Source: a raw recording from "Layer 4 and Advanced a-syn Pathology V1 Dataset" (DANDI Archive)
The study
Alpha-synuclein preformed fibrils, which seed Lewy-like aggregates, were injected into mouse primary visual cortex (V1), and neuronal calcium was imaged there in vivo months later. This file does not say whether this mouse got fibrils or was a control.

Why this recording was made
It is one of many, collected to follow layer 4 activity 3-6 months after injection; this is a spontaneous run at 5 months, not a visual stimulation run. It was not chosen for what it shows and may be uneventful. Two-photon imaging of a live Scnn1a-Cre:GCaMP8s mouse; GCaMP8s, mainly in layer 4 excitatory neurons, brightens when they fire and does not label aggregates. Left: fluorescence, fixed contrast. Right: same field, dF/F above each pixel's 30th percentile in this clip, 0% (black) to +102% (white); fine speckle is noise, embossed edges are tissue motion. The clip runs 0-59.6 s in 150 frames, about 0.4 s apart, each averaging 4 raw frames (1851-2450 of 3000, 10 Hz), so faster changes are blurred. Frames were rigidly aligned and smoothed; bleaching is uncorrected. Scale not recorded; the picture may be rotated or mirrored.

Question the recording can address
Which cells, if any, change in calcium signal during this minute, when, and how are any changes distributed across the field and time?

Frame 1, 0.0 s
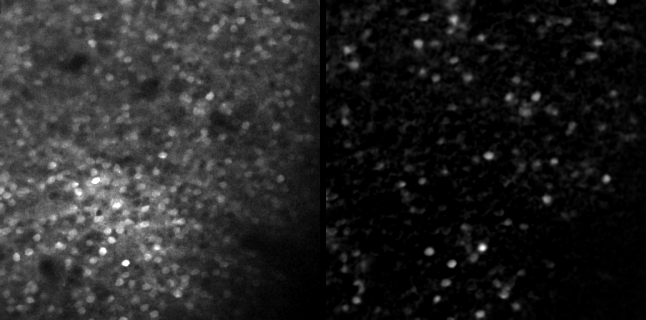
These are excitatory neurons of mouse primary visual cortex, mainly layer 4 cells, which receive visual input from the thalamus, excite one another and pass activity largely to layer 2/3 under the restraint of local inhibitory cells. When one fires, calcium enters through voltage-gated channels and binds GCaMP8s, which brightens and then fades as calcium is cleared. With no stimulus programmed, this run probes ongoing activity, driven probably by recurrent input, thalamic drive and behavioural state. In fibril-injected animals, alpha-synuclein aggregates could disturb that activity by impairing synapses or excitability, but neither treatment nor aggregates can be read from this image.

At the start, the network is sparsely active: a few dozen separate somata stand above their own baselines, scattered among hundreds of labelled cells, with the strongest in the lower part of the densely labelled patch. Most of that patch is dark in dF/F, so its high resting fluorescence probably reflects indicator expression or optical access rather than collective firing. The dark gaps among the cells are probably blood vessels. The active cells form no obvious front or field-wide burst, and one frame cannot tell whether their calcium is rising or decaying.

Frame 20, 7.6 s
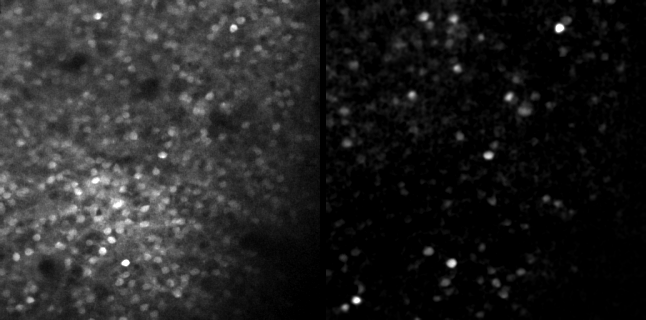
The layer 4 network stays sparsely active while its active members change, with individual neurons firing at different times. Near the upper edge on the sparser side, one cell is brightest around 4 s and fades over the next few seconds, while a close neighbour brightens by 5.2 s and is stronger still at 7.6 s. Another neuron, beside the dense patch, loses its initial signal, flares again at 6.0 s, then loses about half of it over the next second, as expected when a short burst ends and calcium is pumped out.

A lower-field neuron remains elevated throughout, and one near the centre dips and recovers twice. GCaMP8s signals from single spikes usually decay in well under a second, so these cells are probably firing repeatedly. Neighbours rise separately and no wave crosses the field, which fits cell-specific synaptic input better than a shared drive, although averaging hides finer synchrony.

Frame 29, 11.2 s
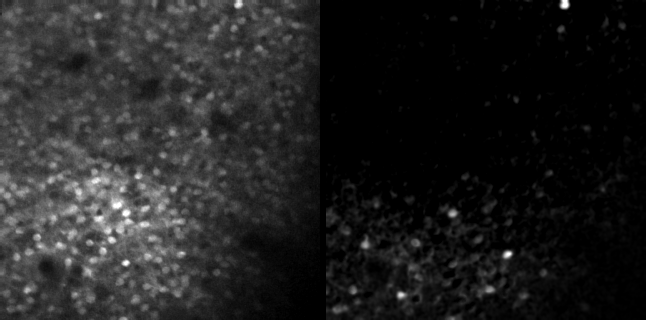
The set of active cells turns over almost completely, though part of this change is probably tissue motion. The lower-field neuron that had stayed elevated starts fading by 8.8 s and reaches baseline, as does the cell near the centre; both weaken over about a second or two, as expected if firing slows and calcium is cleared. A neuron in the upper middle peaks near 8.0 s, then fades by 10.4 s. By 9.6 s a cell at the upper edge has lit up and stays strong, while another beside the dense patch remains elevated to 11.2 s, suggesting repeated firing. Inside the patch, a further cell stands out only at 11.2 s.

The sparser side meanwhile falls below baseline as faint, lacy signal appears between somata in the dense patch. That could be shared axonal and dendritic activity, but crescent-edged cells and newly sharp cells nearby favour a focus shift, which could also contribute to individual changes. It is not good evidence of a travelling wave or regional silencing.

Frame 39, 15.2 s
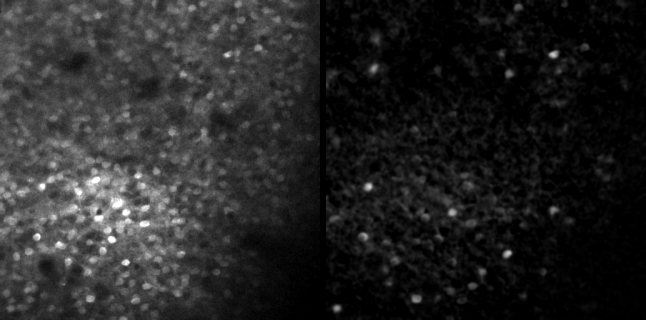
Individual layer 4 neurons keep switching on and off, on top of a field-wide dip and recovery that is probably largely optical. Around 13.2 s somata, the neuropil (the mesh of axons and dendrites between somata) and the dark gaps all lose about a fifth of their light while the cells stay sharp, and most of it returns by 14.0 s. An equal fractional loss at every brightness fits reduced light delivery or collection better than a lull in firing or blur. Blood absorbing the light could add to it, but in mouse V1 cells with a calcium-insensitive label, changes at running onset averaged only about 1% (PMC12119086). Crescent-edged somata at 14.0 s show that the tissue also shifted, perhaps as the animal moved.

Some changes are cell-specific. The upper-edge neuron fades from 11.6 s and is weak by 14.0 s, while the cell inside the dense patch persists through the dip, probably firing repeatedly. A neuron near the patch's margin rises from 14.0 s, peaks at 14.4 s and is declining by 15.2 s; another nearby, inside the patch, flashes at 14.4 s. Several isolated cells on the sparser side are lit by 15.2 s, so that region is not silenced. The faint mesh now spanning much of the field could be shared neuropil activity or optical recovery.

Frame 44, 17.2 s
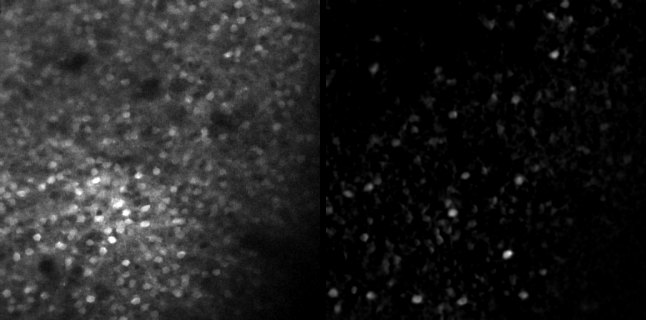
Sparse, cell-by-cell firing continues in layer 4 while a weak shared signal in the dense patch builds and collapses. Between somata there, the neuropil glow is strongest around 15.6-16.0 s, weakens by 16.8 s and is almost gone at 17.2 s. Its diffuse look at the peak leaves room for a brief rise in shared synaptic and axonal activity. The final drop also covers much of the sparse side and leaves small, edge-like fragments, so movement or a focus shift probably accounts for much of it.

Individual neurons follow their own courses. One at the patch's margin holds until 16.0 s, then fades over about a second, as expected when firing slows and calcium is cleared. A patch neuron and one lower down stay elevated throughout, probably through repeated firing, and the upper-side neuron peaks at 15.6 s then weakens. Another, beyond the patch, appears at 16.0 s and persists. Several cells along the lower edge stand out at 17.2 s, too close to the shift to call new firing.

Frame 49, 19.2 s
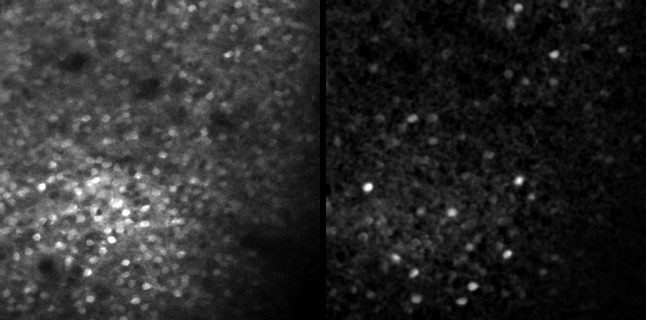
Three separated layer 4 neurons strengthen together, then each follows its own course. At 17.6 s the margin cell that had faded (on the patch's outer side), the inner patch cell that flashed at 14.4 s, and the already active cell beyond the far margin all jump within 0.4 s, peaking or nearly so at 18.0 s. The first two also rose together at 14.4 s, so shared input becomes more plausible, but both episodes follow an optical disturbance and refocusing may contribute. Few other cells jump at 17.6 s, which argues against focus alone. The later divergence is better evidence of separate firing: the inner cell fades over about a second, as expected after a short burst, while the other two stay bright, probably through repeated spiking. Two neurons lower down instead build gradually to 19.2 s.

Of the lower-edge cells that stood out at 17.2 s, two remain elevated, favouring real activity, while others fade by 18.0 s. From 18.8 s a diffuse glow grows in the patch, then spreads across most of the field by 19.2 s. Rising shared neuropil activity would explain it, but a focus change could too.

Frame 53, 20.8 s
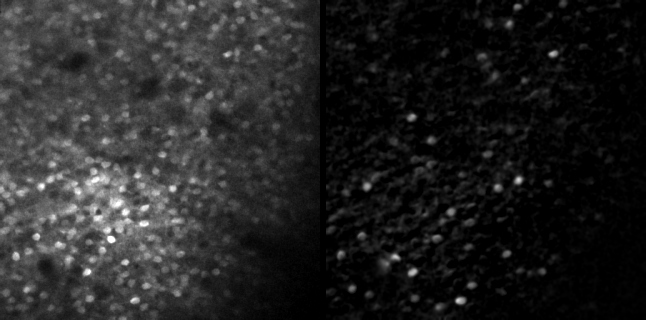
Layer 4 keeps firing sparsely and cell by cell, while the diffuse glow of 19.2 s never builds into a collective burst. The glow weakens by 20.0 s, then breaks into edge-like fragments that change orientation between 20.4 and 20.8 s. The tissue is therefore moving, and the glow's earlier spread remains weak evidence for shared neuropil activity.

Individual neurons still diverge. The cell on the patch's outer side dims steadily from 19.6 s, over more than a second, so its firing is probably tapering rather than stopping at once. A lower neuron instead strengthens, stays strong through 20.4 s and weakens by 20.8 s. Beside the still-elevated cell at the patch's margin, a neighbour emerges gradually from 20.0 s as a whole soma, which favours real firing despite the motion.

A soft glow wider than a soma, touching an active cell by the lower dark gap, is present throughout and clearest at 20.4-20.8 s. It could be an out-of-focus active neuron or local neuropil, but if the gap is a vessel, slight displacement or a change in its diameter could also unmask it.

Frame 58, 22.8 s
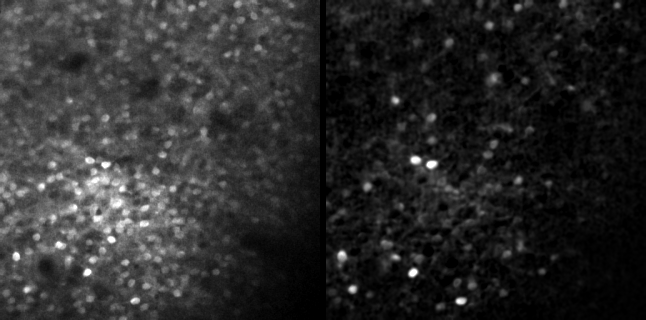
Two neighbouring neurons at the upper margin of the dense patch become strongly active one after the other. The first is faint at 21.2 s and strong by 21.6 s; its neighbour is still weak then, climbs at 22.0 s and matches it by 22.4 s. Both hold to 22.8 s, probably through repeated firing. Shared input or a local connection could explain the pairing, but one episode cannot show either. A softer cell just below flashes at 21.6 s and fades within a second.

The edge-like texture clears by 21.2 s, so these rises are unlikely to be motion. Near the lower dark gap, one neuron dips at 21.2 s, then strengthens and stays elevated, while the soft glow beside the gap dims gradually, fitting decaying calcium or a focus drift. The bright upper-side neuron fades to near baseline by 22.0 s.

A faint mesh with thin, process-like lines appears across the patch at 22.8 s: possibly active neuropil, or neurites shifted into focus.

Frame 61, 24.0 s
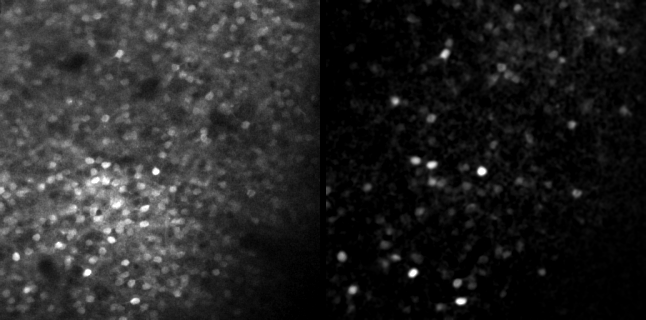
Two more layer 4 neurons start firing within the same 0.4 s as the earlier pair winds down. By 23.2 s one cell at the patch's upper margin and another well away from it, in the upper field, have both brightened; they strengthen by 23.6 s and hold, probably through repeated spiking. Shared input could explain the matching onset, but so could chance. The upper neuron also shows thin processes leaving its soma, clearest at 23.2-23.6 s. These are probably proximal dendrites, where spikes spreading back from the soma admit calcium, though their fading by 24.0 s could be calcium clearance or a focus change.

The pair declines gradually and out of step: the second cell to rise dims first, losing about a third of its signal by 24.0 s, while the first stays near its peak until 23.6 s. That fits firing that tapers separately in each cell. The softer cell below them brightens again at 23.6 s.

The mesh fades from 23.2 s without a burst. By 24.0 s the sparse side's soft glow gives way to ring-like somata (GCaMP is mostly excluded from nuclei), which favours a focus shift there.

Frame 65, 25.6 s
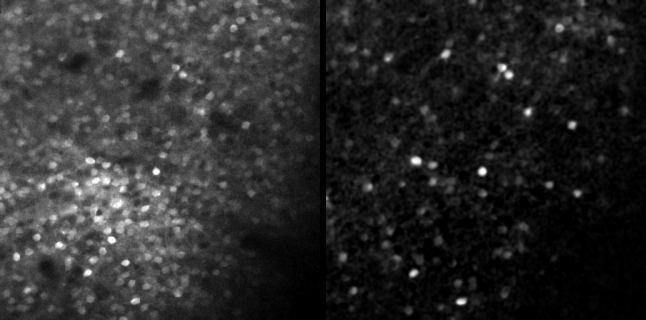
Several layer 4 neurons on the sparser side become active over about a second, again as separate cells. In a touching pair there, one cell begins rising at 24.4 s and is strong by 24.8 s. Its partner climbs more slowly and nearly matches it by 25.6 s. A neuron toward the dense patch and a weaker one in the upper field also brighten by 24.8 s. This cluster of onsets could reflect shared input. A diffuse glow builds on the sparse side too, strongest at 24.8 s without slanted edges, so shared neuropil activity is plausible there, though a focus change could add to both.

The earlier pair at the patch's margin now diverges: the second cell to fire dims until 24.8 s, then rebounds strongly by 25.6 s as its neighbour, the first to fire, fades. Its firing has probably resumed without the neighbour's, which weakens the case for tight coupling.

The upper neuron's thin process shows again at 25.6 s although its soma is slightly dimmer, so focus probably contributes to the process's coming and going. Lower down, a long-elevated cell weakens, probably as its firing tapers.

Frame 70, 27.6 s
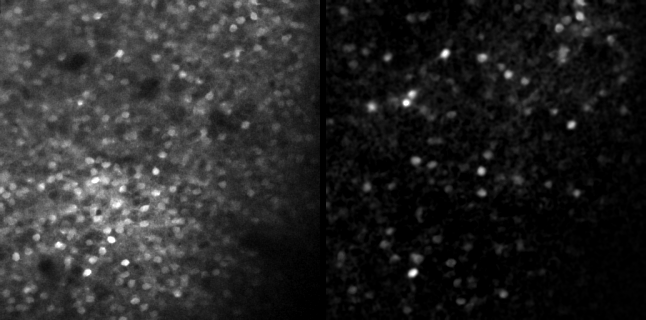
A compact local group of layer 4 neurons becomes active on the sparser side, within about a second, while earlier cells wind down. One cell, barely visible at 26.0 s, is intense by 26.4 s and stays so. Its immediate neighbour emerges at 26.8 s and strengthens by 27.2 s, and a third cell a few cell widths away appears at 26.8 s and holds. Staggered onset could mean shared input reaching cells with different thresholds, or local excitation, but one episode cannot separate these from chance.

The first cell looks smaller than most somata, with faint extensions around it at 26.8 s, so it may be a soma caught off-centre or a thick dendrite in cross-section. The upper neuron also strengthens at 26.4 s, probably through renewed firing. Its thin process points toward this group, which does not show a connection.

Meanwhile the touching pair fades unequally, and the rebounding patch-margin cell declines over about two seconds, suggesting its resumed firing was brief. A neuron near the upper edge brightens from 26.4 s, far from the group.

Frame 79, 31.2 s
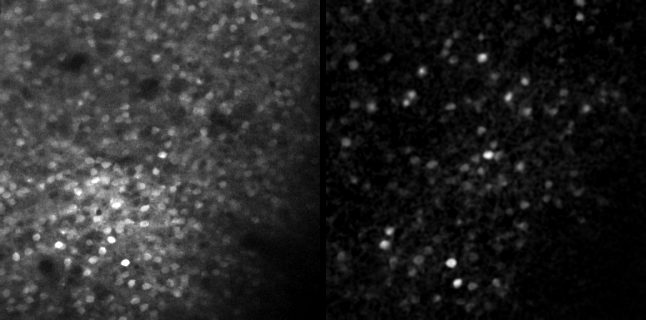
Two separated layer 4 neurons start strong activity in the same short window, and both outlast the motion that precedes it. At 28.0 s edge-like texture shows the tissue shifting; by 28.8 s a cell near the patch's margin, faint before, and another low in the patch are intense. Both hold through 30.4 s, probably through repeated firing, so refocusing alone is an unlikely explanation. Their matching onset could be shared input or chance.

Each has a neighbour on a different course. The margin cell's touching neighbour is clear by 29.6 s but stays weak and fades by 31.2 s. The one above the lower cell builds over more than two seconds and overtakes it as it declines, which fits gradually accumulating spikes. A nearby lower pair also strengthens from 30.0 s.

Earlier activity winds down: the upper neuron fades steadily and is near baseline by 30.4 s, and the compact sparse-side group fades slowly. Single cells there still brighten by 31.2 s, so activity is redistributing, not spreading as a wave.

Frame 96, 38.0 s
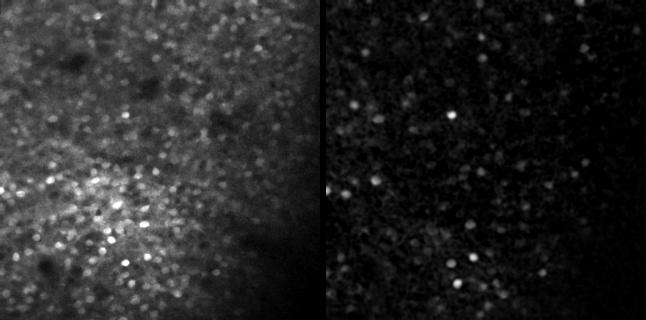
Activity in the lower part of the patch passes among three neighbouring layer 4 neurons, with long overlaps. The lowest cell, which had weakened, climbs again by 32.4 s and keeps strengthening to about 35 s, so its firing has probably picked up. The cell above it stays intense to 33.6 s, then weakens. A third, beside them, jumps from near baseline at 32.0 s to intense at 32.8 s, dips at 33.6 s, then is intense again by 34.0 s and stays so through 36.8 s, as two bouts of spiking would produce. Local excitation or shared input could link these cells, as could independent firing.

At the patch's margin, the bright cell fades by 32.4 s and a nearby neuron peaks at 33.6 s, then declines over several seconds, probably through tapering spikes. A soft band along that margin at 32.4 s could be neuropil, or tissue shifting beside a vessel.

Edge-like texture at 36.8 s signals movement. By 38.0 s an upper-field neuron and two near the patch's outer side have brightened as whole somata, favouring real firing, though refocusing may contribute. Earlier sparse-side cells have mostly faded.

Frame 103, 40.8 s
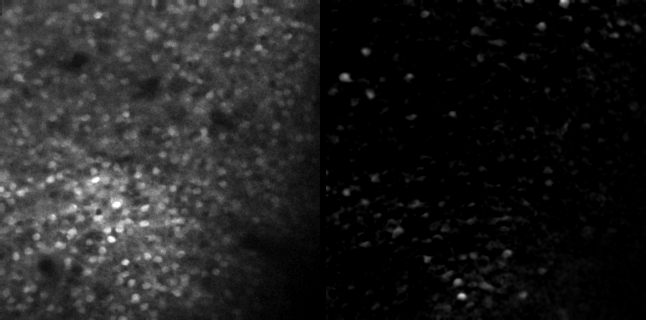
Individual layer 4 neurons keep taking turns, around a brief diffuse glow and two tissue shifts. The bright upper-field neuron loses its signal unevenly over about two seconds, probably as its firing tapers. Low in the patch, the third cell of the earlier trio is weak by 39.2 s; as the lowest one dims, a new neighbour just below it lights up at 39.2 s and stays brightest to 40.8 s. This continues the local hand-over, but independent firing could still produce it.

The glow builds in the patch from 38.8 s, peaks at 39.2 s and is lost by 39.6 s, when the tissue blurs and edges appear. It could be a short rise in shared synaptic and axonal activity, but movement before and after it makes a focus change at least as likely. By 40.0 s two separate upper-field neurons have brightened; one persists while the other fades, and a third is clear by 40.4 s. The field-wide drop at 40.8 s leaves thin edges, so it is probably movement rather than silencing.

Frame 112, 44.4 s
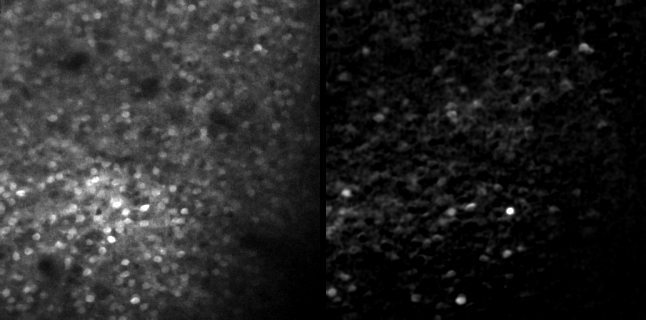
One layer 4 neuron, on the side of the patch facing the dim corner, starts strong activity and sustains it while the field around it dims and recovers. It is intense by 41.6 s and remains so to 44.4 s, most likely through repeated firing. A second patch neuron brightens alongside it and, measured against its own surroundings, stays elevated through the dimming and eases only gradually. Their shared onset could be common input or chance. Low in the patch, a soma touching the cell active since 39.2 s takes over at 41.6 s and stays bright, extending the local hand-over.

From 42.4 to 43.2 s somata, neuropil and the dark gaps all lose about a fifth of their light, while the cells stay sharp. That equal fractional loss, as at 13.2 s, fits reduced light delivery or collection after a spell of movement better than a lull in input or a sideways shift.

The neuropil then brightens across much of the field by 44.4 s, around dark, soma-sized gaps. That fits returning axonal and dendritic activity, but its embossed texture also indicates movement. An upper-field neuron, faint at 44.0 s, is bright by 44.4 s, suggesting new firing.

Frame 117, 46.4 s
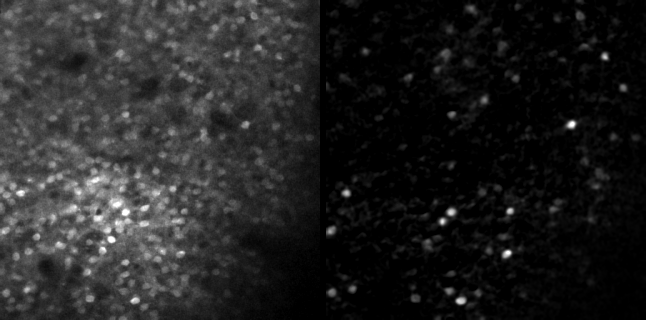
Several separate layer 4 neurons start firing within about a second, as the neuropil glow of 44.4 s breaks up rather than growing into a collective burst. On the sparser side, one cell is clear by 45.2 s and intense by 45.6 s; another above it is faint at 45.2 s and bright by 45.6 s, and a third emerges by 45.6 s. All remain lit at 46.4 s, probably through repeated spiking. Inside the dense patch, a weakly active neuron strengthens as its close neighbour rises from a faint signal at 45.2 s to match it by 46.0 s. This clustering across distant cells could reflect shared input, but chance remains possible.

The long-active cell on the patch's dim-corner side weakens from 46.0 s, as expected if firing tapers and calcium is cleared, while one below it strengthens.

The glow turns into slanted edges by 44.8 s, returns weakly at 45.6 s, then vanishes, so movement probably accounts for much of it. The upper-field neuron bright at 44.4 s dims with that shift, making its "new firing" less certain.

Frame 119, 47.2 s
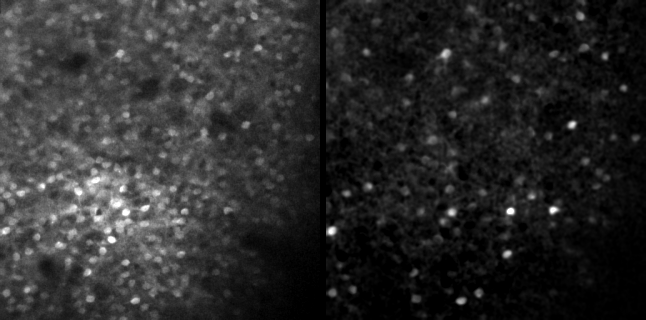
The network gains a diffuse neuropil signal as single layer 4 cells keep switching. From 46.8 s a weak glow appears on the sparse side, and by 47.2 s it reaches the upper part of the dense patch but barely touches the lowest part. It surrounds dark, soma-sized gaps and lacks the slanted edges of 45 s, so shared synaptic and axonal activity is more plausible here. Thin, branching lines near the centre could be active neurites, though an axial focus shift could reveal them too.

Two neurons on the patch's dim-corner side strengthen together: one already active, the other faint at 46.4 s and intense by 47.2 s, probably from repeated firing. An upper-field neuron sharpens and brightens with a short process, so refocusing may add to its rise.

Others wind down through this glow: the patch pair weakens, its lower member most, and the cell below the dim-corner pair dims by 47.2 s, as expected when firing tapers. Two of the recently lit sparse-side cells also fade.

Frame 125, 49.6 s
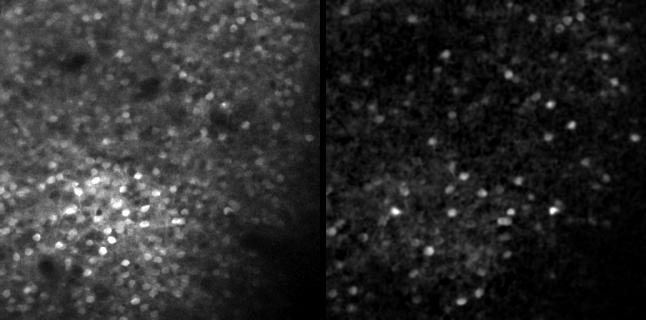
Layer 4 firing moves to new cells, and a neuropil signal centred on the patch appears at the end. At the patch's upper margin, one neuron emerges at 48.0 s, is strong by 48.4-48.8 s, then declines by 49.6 s, probably after a short burst. A lower patch neuron instead builds from 48.0 s to 49.6 s, as expected if spikes add calcium faster than it is cleared. Another patch neuron, weak from 48.4 s, becomes intense only at 49.6 s.

The dim-corner pair now diverges: one member fades over about two seconds while the other stays bright, so their shared rise did not mean shared activity afterwards. Two touching cells just below the fading one emerge by 48.8 s and hold.

The glow of 47.2 s lingers on the sparse side to 48.4 s and thins by 48.8 s. The patch turns streaky at 48.0 s, so some movement contributes, but the tissue is otherwise steady and shared neuropil activity stays possible. The new glow at 49.6 s is softer and strongest in the patch, where shared synaptic and axonal activity is plausible, but one frame cannot exclude a focus shift.

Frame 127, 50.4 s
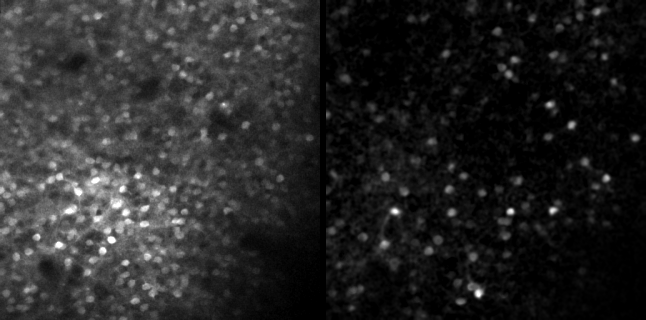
Strong activity resumes in some layer 4 neurons and begins in others, while the neuropil glow recedes to part of the patch. The dim-corner cell that had been fading rebounds by 50.0 s and stays strong, probably through renewed spiking, as the touching cells just below it weaken. Near the bottom of the patch, another neuron climbs from weak to intense over about 0.8 s, with a fainter neighbour emerging beside it. The lower cell that built up to 49.6 s declines, as expected if its firing tapers.

The newly intense patch neuron stays bright, and a thin curved process becomes visible from 50.0 s, running toward a second soma that brightens by 50.4 s. It is probably a dendrite carrying spike-evoked calcium, but it could belong to either cell and does not show a synapse.

The glow is weaker by 50.0 s; by 50.4 s it has gone from the sparse side but persists faintly in the patch, around the cell with the process. Fine processes and ring-like somata sharpen at the same time, so a focus shift probably contributes, although a brief neuropil event remains possible.

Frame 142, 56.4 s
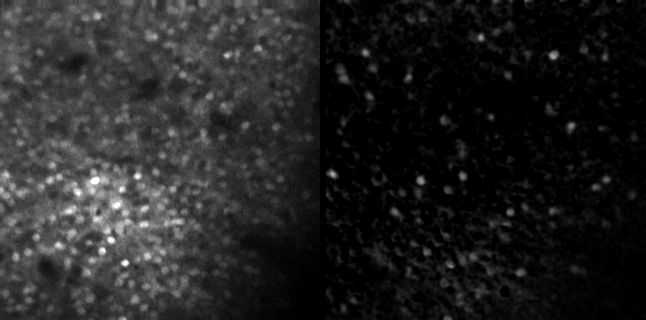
Layer 4 neurons keep exchanging activity cell by cell until movement obscures the field. Two neurons across the patch's upper part strengthen in close succession, one by 50.8 s and the other by 51.2-51.6 s, then part: the first fades from 52.4 s, with a partial recovery near 53.6-54.0 s, while the other stays bright to 55.2 s, probably through repeated firing. Between them, a third emerges at 52.4 s and builds to 54.4 s. The bottom neuron declines from 50.4 s and is weak by 52.0 s, as expected after a short burst, whereas the one with the curved process declines over several seconds. That process fades while its soma is still intense, so its earlier visibility owed more to focus than I suggested.

On the sparse side, a compact signal beside a dark gap widens into a halo at 52.4 s, probably an active cell drifting out of focus, and fades. Its neighbour dips, then stays intense from 53.6 to 55.2 s.

At 56.4 s the tissue blurs and edge fragments fill the patch, so the widespread dimming is probably movement rather than silencing.

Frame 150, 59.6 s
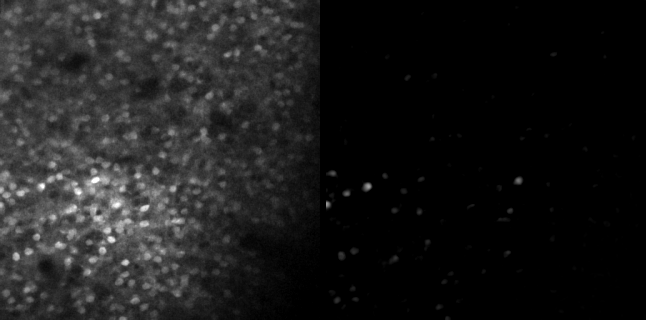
Three neighbouring layer 4 neurons at the dense patch's outer end become active in turn, then the whole field drops below baseline. The first is already bright at 56.4 s and peaks around 57.6-58.0 s. The second emerges by 57.6 s and is intense at 58.0 s, and the third appears only at 58.4 s and is the brightest by 59.2 s. The third does not rise alone: a cell inside the patch and one across it light up in the same 0.4 s, and these are the three that jumped together at 17.6 s. Shared input could explain the repeat, though tissue movement precedes both episodes and refocusing may contribute. On the sparse side, one cell flares at 57.2 s and fades by 58.4 s, probably after a short burst.

By 59.2 s somata, neuropil and dark gaps have all lost roughly a sixth of their light, from 58.8 s, while the cells stay sharp. Sideways motion or blur explains this poorly, and a lull in firing should not dim structures of every brightness so evenly, so reduced light delivery or collection is more likely. The third neuron and one across the patch still stand out, probably still firing.

Across the minute, layer 4 firing stays sparse and cell-specific, without a convincing collective burst.

